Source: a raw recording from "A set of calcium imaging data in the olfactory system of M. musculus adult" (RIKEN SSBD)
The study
The authors use two-photon GCaMP imaging in living adult mice to record from olfactory sensory neurons, their axon terminals in olfactory bulb glomeruli, and mitral/tufted (M/T) cells, comparing activity during nasal airflow (natural breathing, artificial sniffing or continuous flow) and during odors at several dilutions.

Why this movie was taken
It is one of a series of short scans of the dorsal bulb in an anesthetized mouse, showing M/T cell dendrites in glomeruli with the calcium indicator GCaMP3. No odor is listed, and sniff times and airflow condition are unknown. Both panels show the same 509 x 56 µm strip (0.66 µm per displayed pixel). Top: GCaMP3 fluorescence in gray, fixed contrast, lightly smoothed. Bottom: dF/F after 5 µm blurring; black no change, red to yellow to white increases (+12, +32, +60% or more), blue to cyan decreases (-10, -20%). The reference is the mean of the whole movie, not a resting baseline, and detector offset is not subtracted. There are 120 frames, 0.061 s apart (0.0 to 7.3 s). Motion and bleaching are not corrected. Individual glomeruli and cells are not labelled.

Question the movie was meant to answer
Without a listed odor, does fluorescence in M/T dendrites change over time, and if so where, and with any regular rhythm?

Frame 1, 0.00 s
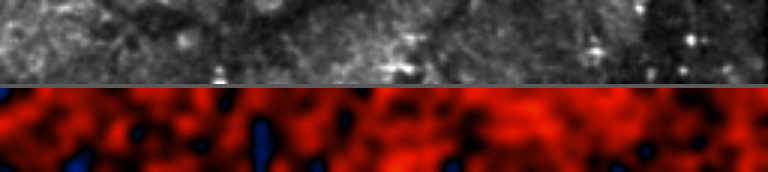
Mitral and tufted (M/T) cells are the output neurons of the olfactory bulb, and each typically sends one apical dendrite into a single glomerulus. There its tuft receives glutamate from sensory axons that share one odorant receptor, while periglomerular and short-axon cells shape the input. Firing and synaptic drive let calcium into the tuft, and GCaMP3 reports this as brighter fluorescence, smoothing fast spiking over hundreds of milliseconds. Other work shows that many olfactory sensory neurons also respond to the pressure of airflow, so breathing alone can drive glomeruli rhythmically. With no odor listed, the movie tests for such drive, and 16 frames per second should resolve a breathing rhythm of a few hertz.

The indicator outlines patches of fine-textured neuropil, probably the dendritic tufts of several glomeruli, separated by dimmer gaps. Compact bright spots could be cell bodies or thick dendrites cut in cross-section. Most of the strip sits modestly above its movie average, most continuously across a broad neuropil region beside the brightest patch, with only small spots below average. The tufts may therefore begin with raised calcium, perhaps in one phase of a breathing cycle, but later bleaching would also make the first frame look high. One frame cannot show a rhythm.

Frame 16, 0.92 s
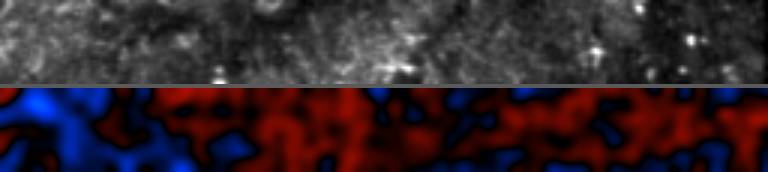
The M/T tufts in the centre of the strip are already cycling. Their fluorescence is about 4-10% below its movie average at 0.12, 0.49 and 0.80 s, and about 5% above at 0.25, 0.61 and 0.92 s, so the lows are 0.31-0.37 s apart. The tufts beyond the brightest patch rise and fall in step. That pace, near 3 Hz, lies within the 2-4 Hz breathing of anesthetized rodents (PMC7378796), so airflow-driven input arriving with each breath is a real candidate.

Each swing takes about 0.06-0.2 s. GCaMP3 releases calcium with a half-time of about 130 ms at body temperature (PMC4630588), so such falls are fast but possible if tufts hold raised calcium between breaths. Breathing could also pulse the brain and carry dendrites through focus, so three cycles do not yet establish a neural rhythm.

The raised signal of the first frame vanishes only from the centre at the first dip. The far end, with its compact spots, stays about 4-13% up until 0.92 s. Other scans of this series also start raised for about a second, so this looks like settling or bleaching at scan onset rather than tuft calcium. By 0.92 s the near end, the broad neuropil opposite the compact spots, is about 5% below average.

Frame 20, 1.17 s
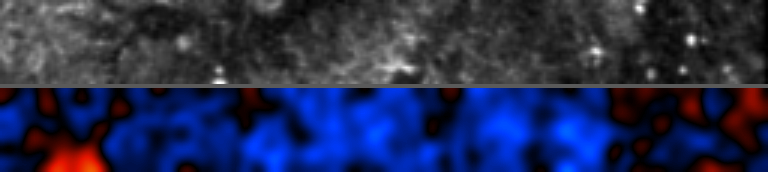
A small territory of M/T neuropil at the near end now gives the first plausible sign of local calcium entry. Near average at 1.04 s, it brightens by about 12% at 1.10 s and 16% at 1.17 s, with its brightest part higher. It spans about 40 µm and is cut off by the imaged edge, so it could be part of one glomerulus whose tufts are receiving synaptic drive. The fast onset suits GCaMP3, but two frames are too few to show its decay.

Meanwhile the central neuropil slides from slightly above average to about 11% below over 0.2 s, and the tufts beyond the brightest patch fall with it. This low comes 0.37 s after the one at 0.80 s, keeping the earlier spacing, so a rhythm near 3 Hz is emerging. Calcium falling between breath-driven bouts of input would look like this, and the decline is slow enough for GCaMP3. A tilting focal plane could also dim the centre while brightening one end, so movement remains a serious alternative.

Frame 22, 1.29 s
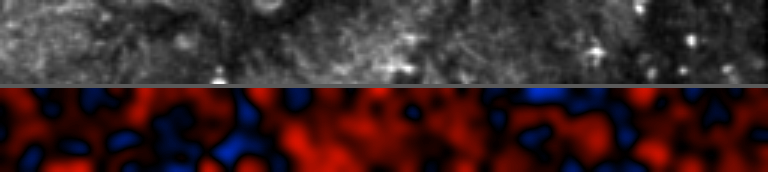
The central M/T tufts rebound within two frames, from about 11% below their movie average at 1.17 s to 6% above at 1.29 s, as a shared burst of synaptic drive could produce. The centre is back near average by 1.23 s, while the tufts beyond the brightest patch are still about 5% low and turn positive only at 1.29 s. The two territories are therefore close in time but not identical. The curved process beside the brightest patch keeps nearly the same contrast through the rise, so refocusing of the dendrites is not what this recovery shows, although small movement in depth cannot be excluded.

The small territory at the near edge declines from about 16% to 6% over the same two frames. GCaMP3 sheds half its calcium in about 130 ms at body temperature (PMC4630588), so brief local calcium entry remains possible there, beside a tilt of the focal plane. The central lows at 0.12, 0.49, 0.80 and 1.17 s are 0.31-0.37 s apart, regular to within one frame. Breathing could be driving the tufts, moving the brain, or both.

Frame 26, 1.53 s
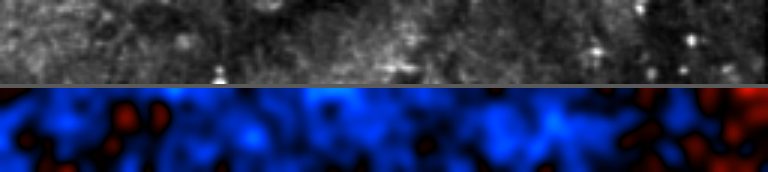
The M/T neuropil enters its broadest and most sustained dip so far, as expected if many tufts lose calcium together between breath-driven bouts of input. At 1.35 s most tufts are still slightly above average. The central neuropil drops at 1.41 s to about 9% low, the tufts beyond it reach about 11% low by 1.47 s, and the near end is about 6% low by 1.53 s. The compact spots stay in place, so no large sideways shift explains it.

Periglomerular inhibition could deepen such a fall. Glomeruli with different receptors need not differ much here, because airflow reaches them all; in other work about two-thirds of tufted cells lock to breathing without odor (PMC7378796). The one-frame drop of about 12% at 1.41 s is nevertheless steep for GCaMP3 and would require considerable calcium-bound indicator beforehand, so a contribution from movement in depth remains plausible. Central lows continue every 0.31-0.37 s, near 3 Hz.

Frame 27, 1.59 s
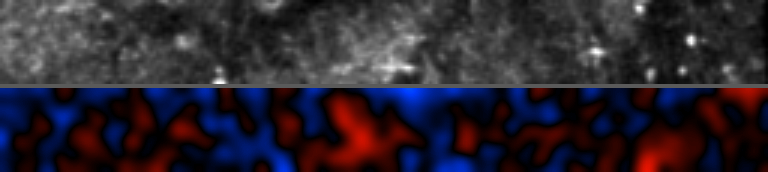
The central M/T tufts come out of the broad dip within a single frame, from about 12% below their movie average to near it. Tufts beyond the brightest patch recover almost as far. GCaMP3 can begin to rise this quickly, so a shared burst of airflow-driven input is a possible cause; movement of the tissue in depth is another.

The dendrites themselves do not decide between them here. The compact spots barely shift, and the curved process beside the brightest patch stays faint, much as in the dip, so the brightness returns without clear refocusing. Part of the brightest patch and a small area near the far end rise about 10-15% above average. These could be local calcium entry, but only if they persist and decay over the next few frames. The rise comes on schedule for the rhythm near 3 Hz, which now spans several cycles without proving a neural source.

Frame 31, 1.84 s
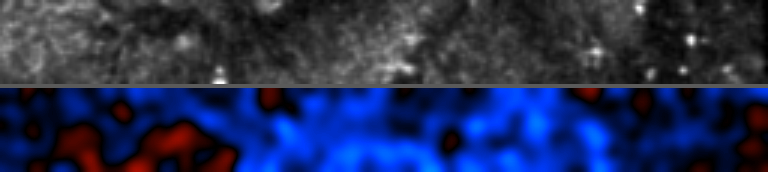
The central M/T neuropil falls again after a brief high, together with the tufts beyond the brightest patch. Both sit about 4-5% above average at 1.66 s, then decline stepwise to about 12-13% below at 1.84 s, while the far end falls only about 5%. A decline over roughly 0.2 s suits GCaMP3 tufts losing calcium after a breath-driven input, and its concentration in two glomerulus-sized territories fits local circuits better than the whole field moving.

Focus is not irrelevant, however. The curved process beside the brightest patch is clear at 1.72 s and has nearly disappeared by 1.84 s, so some movement in depth probably accompanies this dip. The local rises at 1.59 s largely fade by 1.72 s, too briefly to establish calcium entry.

A neuropil patch between the near end and the centre stays about 3-5% raised, brighter in spots, throughout the dip. Local activity or tissue tilt could explain it. This trough comes 0.31 s after the last, within the regular spacing.

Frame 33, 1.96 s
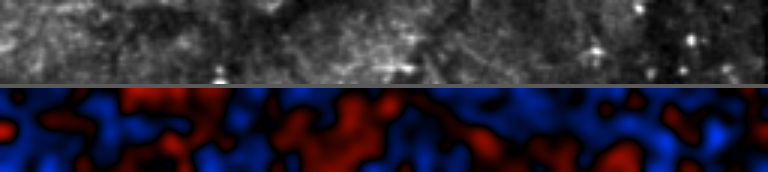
The central M/T neuropil leaves its trough abruptly, rising from about 12% below its movie average at 1.90 s to average at 1.96 s, with patches 5-10% above. This cycle gives the clearest case so far of dendrites also changing focus. The curved process beside the brightest patch is almost invisible at 1.84 s, reappears at 1.90 s before the neuropil brightens, and is sharp at 1.96 s, when part of it lies along a narrow band of raised signal. Some tissue movement in depth therefore seems likely.

Movement need not account for the neuropil itself. The curved process changes while brightness is still flat, and brightness then jumps while the process changes little, so the two are not locked together. A burst of airflow-driven input could start the GCaMP3 rise within one frame.

The recovered states at 0.61, 0.92, 1.29, 1.59 and 1.96 s are 0.31-0.37 s apart. A rhythm near 3 Hz is now clear in the fluorescence, matching the pace of breathing under anesthesia, but its neural origin is not yet demonstrated.

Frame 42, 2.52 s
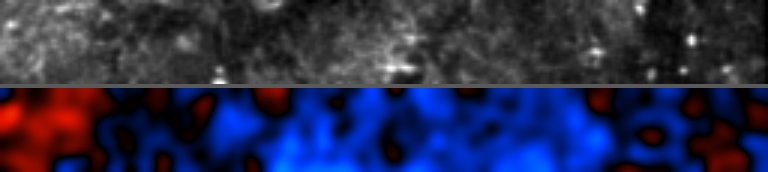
The central M/T neuropil goes through another full cycle and starts a third dip, keeping the rhythm near 3 Hz. It peaks weakly at 2.02 s, reaches a trough about 6% below average at 2.21 s, peaks again at 2.39 s, and is about 10% below by 2.52 s. The tufts beyond the brightest patch follow with a deeper trough, about 12% below at 2.21 s. Highs and lows stay 0.31-0.37 s apart, as breath-driven input would produce.

The fall at 2.45-2.52 s is about 7-8% in one frame. GCaMP3 could allow that if the tufts still held substantial calcium, and the curved process beside the brightest patch keeps its contrast, so defocus is not evident in this drop. Over the same step, neuropil at the near end brightens across about 65 µm, by about 7% overall and 10-20% in places. Local airflow-driven input there and breathing-linked tilt are both possible; a decay slower than the central recovery would favour calcium.

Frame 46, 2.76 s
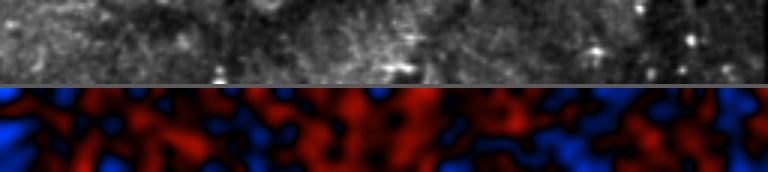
The raised M/T neuropil at the near end peaks and fades while the centre recovers. It is about 10% above its movie average at 2.58 s, higher in spots, still about 8% up at 2.64 s, 3% at 2.70 s and near average by 2.76 s. A loss of half within about 0.1 s is quick but close to what GCaMP3 allows, given a half-time of about 130 ms for calcium release (PMC4630588). Brief local calcium entry and tissue movement therefore both remain possible.

The centre reaches its low of about 13% below average at 2.58 s and is about 8% above by 2.70 s. At 2.64 s both regions change mainly along the same side of the strip. That side is scanned later in each frame, so the change began partway through the frame and is not a difference between dendrites.

The central high at 2.70 s follows the one at 2.39 s by 0.31 s. The rhythm near 3 Hz continues, as breath-driven input to the tufts would predict.

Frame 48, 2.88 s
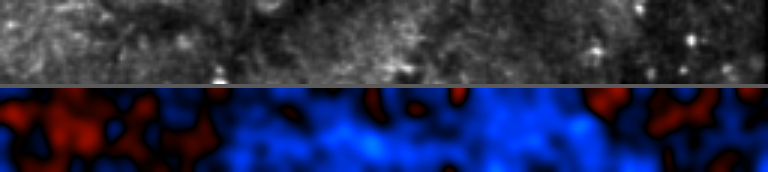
The central M/T neuropil starts another fall, on schedule for the rhythm near 3 Hz. From about 4% above its movie average at 2.76 s it drops to about 10% below by 2.88 s, and the tufts beyond the brightest patch fall from average to about 13% below. A loss of some 13-14% within 0.12 s is fast, but GCaMP3 should release nearly half its calcium in that time (PMC4630588 gives a half-time near 130 ms), so the fall is possible if breath-driven input leaves the tufts with a substantial calcium load. This low comes 0.31 s after the one at 2.58 s.

The dendrites argue against a pure focus change. A curved process beside the brightest patch stays sharp at 2.82 s, although the neuropil around it has already dimmed, and fades partly only by 2.88 s. Focus and brightness are therefore not locked together, which leaves more room for airflow-driven calcium. The near end rises by only about 3% at 2.88 s, too little to show a tilt.

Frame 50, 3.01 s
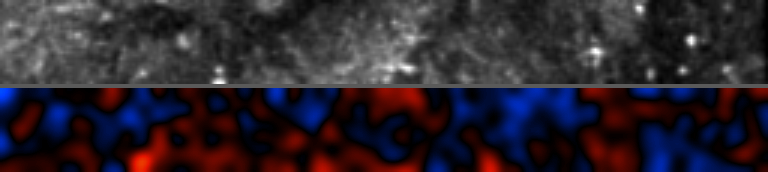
A compact M/T structure between the near end and the centre lights up, giving the strongest local candidate for calcium entry so far. The spot, about 6 µm across, was already faintly visible at the same place. It brightens by about 40% at 2.94 s and 65% at 3.01 s above its usual level, while the neuropil around it changes far less. It could be a thick dendrite or small soma gaining calcium after synaptic drive or a burst of spikes, or one moving into focus; a decay over several tenths of a second at a fixed position would favour calcium.

The central neuropil completes another cycle independently of it. The centre is still about 7% below its movie average at 2.94 s, and the tufts beyond the brightest patch are at their lowest, 13% down. By 3.01 s the centre is slightly above average and the tufts beyond lag slightly low. The curved process there changes little in contrast, so this rise is not clearly a return to focus, and it keeps the rhythm near 3 Hz.

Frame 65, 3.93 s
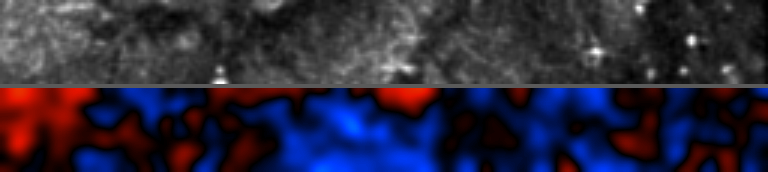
The compact M/T structure that lit up at 2.94 s decays as calcium reported by GCaMP3 would. It stays fixed in place and fades from about 65% above its usual level at 3.01 s to 40% at 3.07 s, about 25% at 3.25-3.31 s and near baseline by about 3.7 s, outlasting a full cycle of the surrounding tufts. A thick dendrite or small soma probably fired or received strong drive here, though slow drift in depth is not excluded.

The central tufts keep cycling, with highs at 3.07, 3.44 and 3.80 s and lows at 3.25, 3.56 and 3.93 s, still near 3 Hz.

At 3.80 s the strip shows its broadest rise since the movie began, with the near end about 12% up and one margin of the brightest patch nearly 30%. The near end had climbed gradually from 3.62 s, so it does not simply oppose the centre as a see-saw tilt predicts. By 3.93 s the centre is back below average, while the near end keeps about 6% and the margin 12%. Airflow-driven calcium or whole-tissue movement could contribute.

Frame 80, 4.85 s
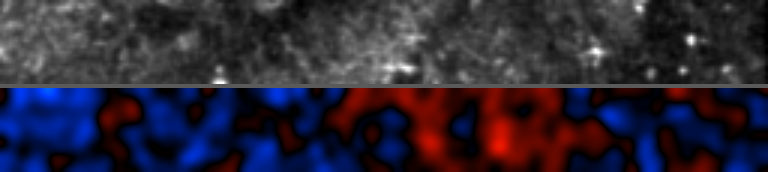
A second compact M/T structure switches on, in the tufts beyond the brightest patch close to the curved process. Level with its surroundings for the previous 4.5 s, it starts to rise at 4.60 s, stands about 70% above its usual level at 4.72 s, and is still about 60% up at 4.85 s. A fast rise followed by persistence at a fixed point suits GCaMP3 calcium in a single dendrite or small soma better than breathing movement, which would take it out again within a cycle.

The surrounding tufts continue their own rhythm. Central highs come at 4.11, 4.42 and 4.78 s and lows at 4.29 and 4.60 s, each 0.31-0.37 s after the last. Tufts beyond swing from about 10% low at 4.60 s to 9% high at 4.78 s and remain 5% up at 4.85 s, when the centre has already fallen to average.

The raised near end seen at 3.93 s is near average by 4.05 s. It fell smoothly over about 0.25 s from 3.80 s, which GCaMP3 would permit. By 4.85 s it is about 7% low.

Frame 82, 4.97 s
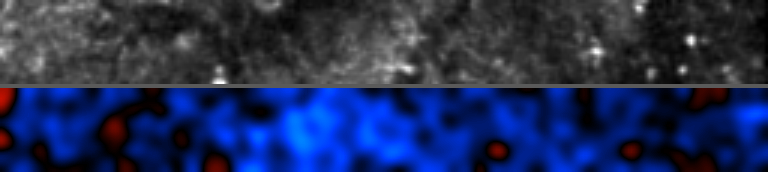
The central M/T tufts fall to their deepest low so far, about 14% below the movie average at 4.97 s. The tufts beyond the brightest patch follow a little later, from 5% above at 4.85 s to 8% below. The centre leads, already 9% low at 4.91 s when the tufts beyond are only 2% low, so the two territories, probably different glomeruli, keep slightly different timing within the same breath-paced cycle.

The compact structure that lit up beyond the brightest patch stays about 55-60% above its usual level while the neuropil around it falls. That persistence favours a calcium transient in one dendrite or small soma over the whole patch leaving focus. The nearby curved process also keeps its contrast through the fall.

The near end stays about 5-7% low instead of rising opposite to the centre, so a see-saw tilt does not explain this cycle. Shared loss of airflow-driven input or movement in depth could. The low falls 0.37 s after the one at 4.60 s, in step with the rhythm near 3 Hz.

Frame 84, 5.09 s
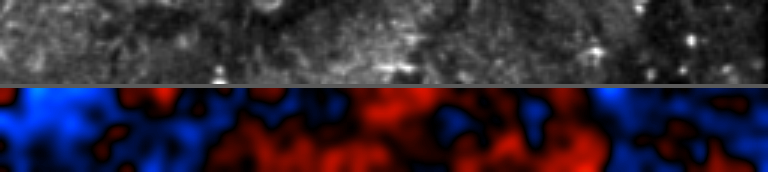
The central M/T neuropil rebounds within two frames, as the next bout of breath-driven input would produce. It is still about 7% below its movie average at 5.03 s and about 5% above by 5.09 s, with the tufts beyond the brightest patch rising by almost as much. The curved process beside that patch keeps nearly the same contrast in both frames, so the brightening is not preceded by a visible return to focus.

The compact structure near that process is brightest again at 5.03 s, about 70% above its usual level, and remains 50% up at 5.09 s. It has now stayed raised for about 0.4 s, longer than a full cycle, in a manner expected of GCaMP3 after calcium entry into a single dendrite or small soma.

Meanwhile the near end is about 9% low. It was already low during the central dip, so this is not a clean opposite response; bleaching, movement or reduced drive could contribute. The last central high was at 4.78 s, so this rise arrives on schedule for a rhythm near 3 Hz.

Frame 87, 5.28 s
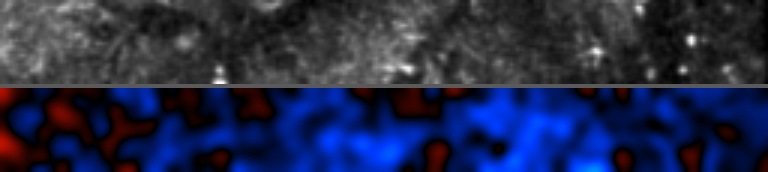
The central M/T neuropil completes its rise and falls again with the breath-paced cycle. It peaks at 5.15 s, about 11% above its movie average and higher around the brightest patch, is still 5% up at 5.21 s and about 7% low at 5.28 s. The tufts beyond go from about 6% above to 11% below over the same frames. The one-frame losses of about 12% are steep for GCaMP3, so a contribution from movement in depth cannot be dismissed, although tufts that hold raised calcium could shed it nearly this fast.

The compact structure beyond the brightest patch behaves differently. It declines slowly, from about 50% at 5.15-5.21 s to 40% at 5.28 s, while its surroundings swing through high and low. This is the gradual fall expected of a GCaMP3 transient.

The near end, low at 5.09 s, returns to average by 5.21-5.28 s as the centre falls. Local recovery or a small tilt could explain that. The central peak comes 0.37 s after the one at 4.78 s, so the rhythm near 3 Hz is unbroken.

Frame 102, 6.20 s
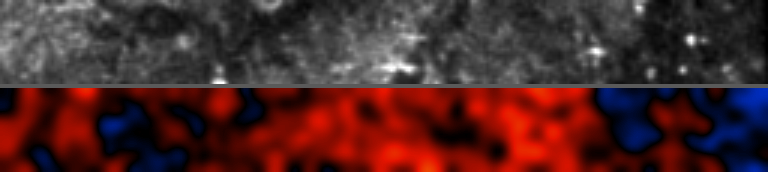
The central M/T tufts pass through three more breath-paced cycles on a rising level. Their highs come at 5.52, 5.83 and 6.13 s, at about 6%, 14% and 14% above the movie average, and their lows at 5.34, 5.64 and 6.01 s. The low at 5.64 s only returns to average, so two bouts of airflow-driven input may have partly summed, as slow GCaMP3 would allow. The spacing of 0.31-0.37 s keeps the rhythm near 3 Hz.

At 5.77 s the rise is strongest along one margin of the brightest patch, about 20-30%, while the near end is about 5% low and the curved process beyond the patch is crisp. At 6.20 s the tufts beyond reach 14% and the near end about 7%, yet that process is softer. Large rises thus occur with the process sharp or soft, which argues against focus as their main cause.

The compact structure that lit up at 4.60-4.72 s has fallen to about 20-40% by 5.6-5.8 s and reaches baseline near 6.0 s, completing a transient of more than a second. So late and wide a rise also makes strong bleaching unlikely.

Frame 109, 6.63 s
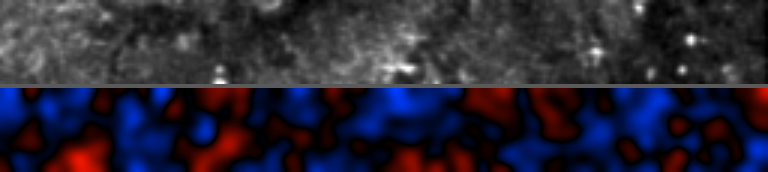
The M/T neuropil loses its broad rise within about 0.2 s and completes another breath-paced cycle. The central tufts, high at 6.13 s, are only about 4% above their movie average at 6.26 s and 5% below at 6.32 s. They recover to about 10% above at 6.50 s and fade to average by 6.63 s. The decline from 6.20 s is quick but not impossible for GCaMP3, so it does not separate calcium loss from movement in depth.

The near end lasts slightly longer. It is about 6-7% up at 6.20-6.26 s, strongest along one side, near average at 6.32 s and about 9% low at 6.50 s, when the centre is high. A briefly delayed glomerular response, local inhibition or a tilt of the tissue could cause that reversal. Since the near end has sometimes risen with the centre and sometimes against it, it does not follow the rhythm consistently.

The central highs at 6.13 and 6.50 s are 0.37 s apart and the lows at 6.01 and 6.32 s 0.31 s, so timing stays near 3 Hz, as repeated airflow-driven input would predict.

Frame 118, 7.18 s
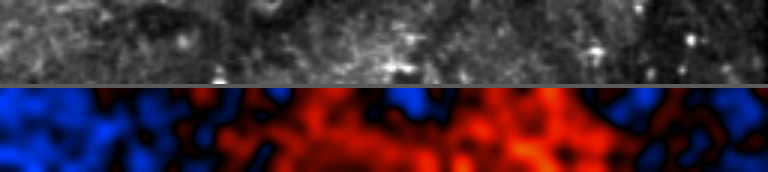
The M/T tufts just beyond the brightest patch rise twice more, each time filling much the same territory, about 100 µm long, as one glomerulus receiving airflow-driven input with each breath would. They are about 8% below their movie average at 6.69 s, 13-16% above at 6.81-6.93 s, near average at 6.99-7.05 s, and 16% above again at 7.18 s. The first rise outlasts that of the centre: at 6.93 s these tufts still hold about 12% while the central neuropil is back to 2%. Such a lag suits glomeruli with different timing better than one rigid movement, although motion in depth that differs along the strip is not excluded.

The near end is about 6-9% low at both peaks and near average between them, which could reflect tilt or opposed local activity. The curved process shows no clear sharpening with the rises, so focus does not account for them.

Highs at 6.50, 6.87 and 7.18 s keep the rhythm near 3 Hz. Late in the movie, fluorescence clearly cycles in specific glomerulus-sized territories, but breathing itself was not recorded.

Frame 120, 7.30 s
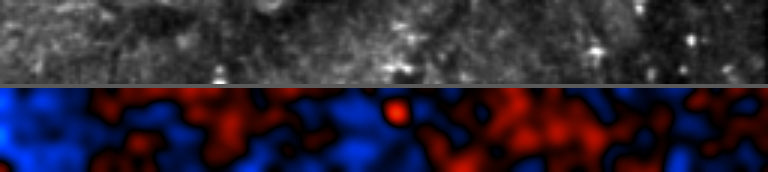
A compact M/T structure beside the brightest patch brightens steadily as the tissue around it dims, a likely start of local calcium entry. It stands about 30% above its usual level at 7.18 s, 40% at 7.24 s and 60% at 7.30 s, at a fixed place, after lying near baseline with the neighbouring neuropil. A thick dendrite or small soma could be gaining calcium here; a small shift in depth remains possible, and the movie ends before its decay can be seen.

The two cycling territories leave their last high at different speeds. The centre falls from about 7% above its movie average at 7.18 s to 1-2% below at 7.30 s, lower beside the brightest patch. The tufts beyond hold about 13% at 7.24 s and 6% at 7.30 s. Both declines are within reach of GCaMP3, and the difference suits glomeruli with slightly different breath-locked timing. The near end stays about 5-9% low throughout.

The movie ends with a clear regional rhythm near 3 Hz. Airflow-driven M/T calcium is its likeliest source, but without a breathing record or depth correction it is not proven.

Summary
Mitral and tufted (M/T) cells send apical dendrites into glomeruli, where sensory axons drive them and local interneurons shape that drive. GCaMP3 reports the resulting calcium, releasing it with a half-time of about 130 ms at body temperature (PMC4630588). In other work, airflow alone excites sensory neurons, and many tufted cells lock to breathing without odor (PMC7378796).

Here, after a start raised for about a second, as in other scans of the series, two M/T territories cycled throughout: the central neuropil, about 130 µm wide, and the tufts beyond the brightest patch, about 100 µm. Each swung by about 15% from low to high, 21 times, every 0.31-0.37 s. The near end fluctuated slowly and showed no measurable part of this rhythm. Dendrites did not shift sideways by more than a few tenths of a micrometre, and fine texture mostly scaled with brightness. Airflow-driven calcium is therefore the likeliest main cause, with some movement in depth.

Three compact structures also lit up, at 2.94, 4.60 and 7.18 s. Two decayed over about half a second to more than a second, as GCaMP3 transients do.

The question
Answered for fluorescence. It changes without a listed odor, in two glomerulus-sized territories, with a regular rhythm of about 2.9 Hz that misses no cycle. The spacing of highs varies only by the length of one frame. Frames at 2.88 and 5.15 s show opposite states of the centre. The rate lies within the 2-4 Hz breathing of anesthetized rodents (PMC7378796).

Its neural origin is likely but not proven. In favour, the rhythm stops at territory borders, the centre leads the tufts beyond by about 15 ms, and compact spots outside the territories barely follow it. A small sideways tremor near 4.2 Hz leaves no trace in brightness. Two of three other scans have a similar rhythm in restricted patches, and one has almost none. Against, one-frame falls of about 12% (1.35-1.41, 5.21-5.28 s) are steep for GCaMP3, and some processes change focus (1.84-1.96 s). A sniff record, a no-airflow scan and correction in depth are missing.

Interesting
1. The tufts beyond the brightest patch often lag the centre, as at 4.91 and 6.93 s. They could be glomeruli with different receptors keeping different phases of each breath (moderate confidence in the lag, low on its cause). Faster scans with recorded breathing, with and without nasal airflow, plus a calcium-insensitive red label, would test it.

2. Compact structures switched on at 2.94 and 4.60 s, rose about 65-70%, and decayed at a fixed place while surrounding tufts kept cycling. They are probably single dendrites or small somata with calcium entry (moderate confidence). A third was still rising when the movie ended. Volume imaging would rule out drift in depth and show which cell each belongs to.

3. The near end brightened over about 0.2 s at 2.52-2.64 and 3.62-3.93 s, without a fixed relation to the rhythm. It could hold a glomerulus with weak or irregular drive, or be tissue that moves differently (low confidence). Repeated scans of the same site, with odor stimulation, would separate these.

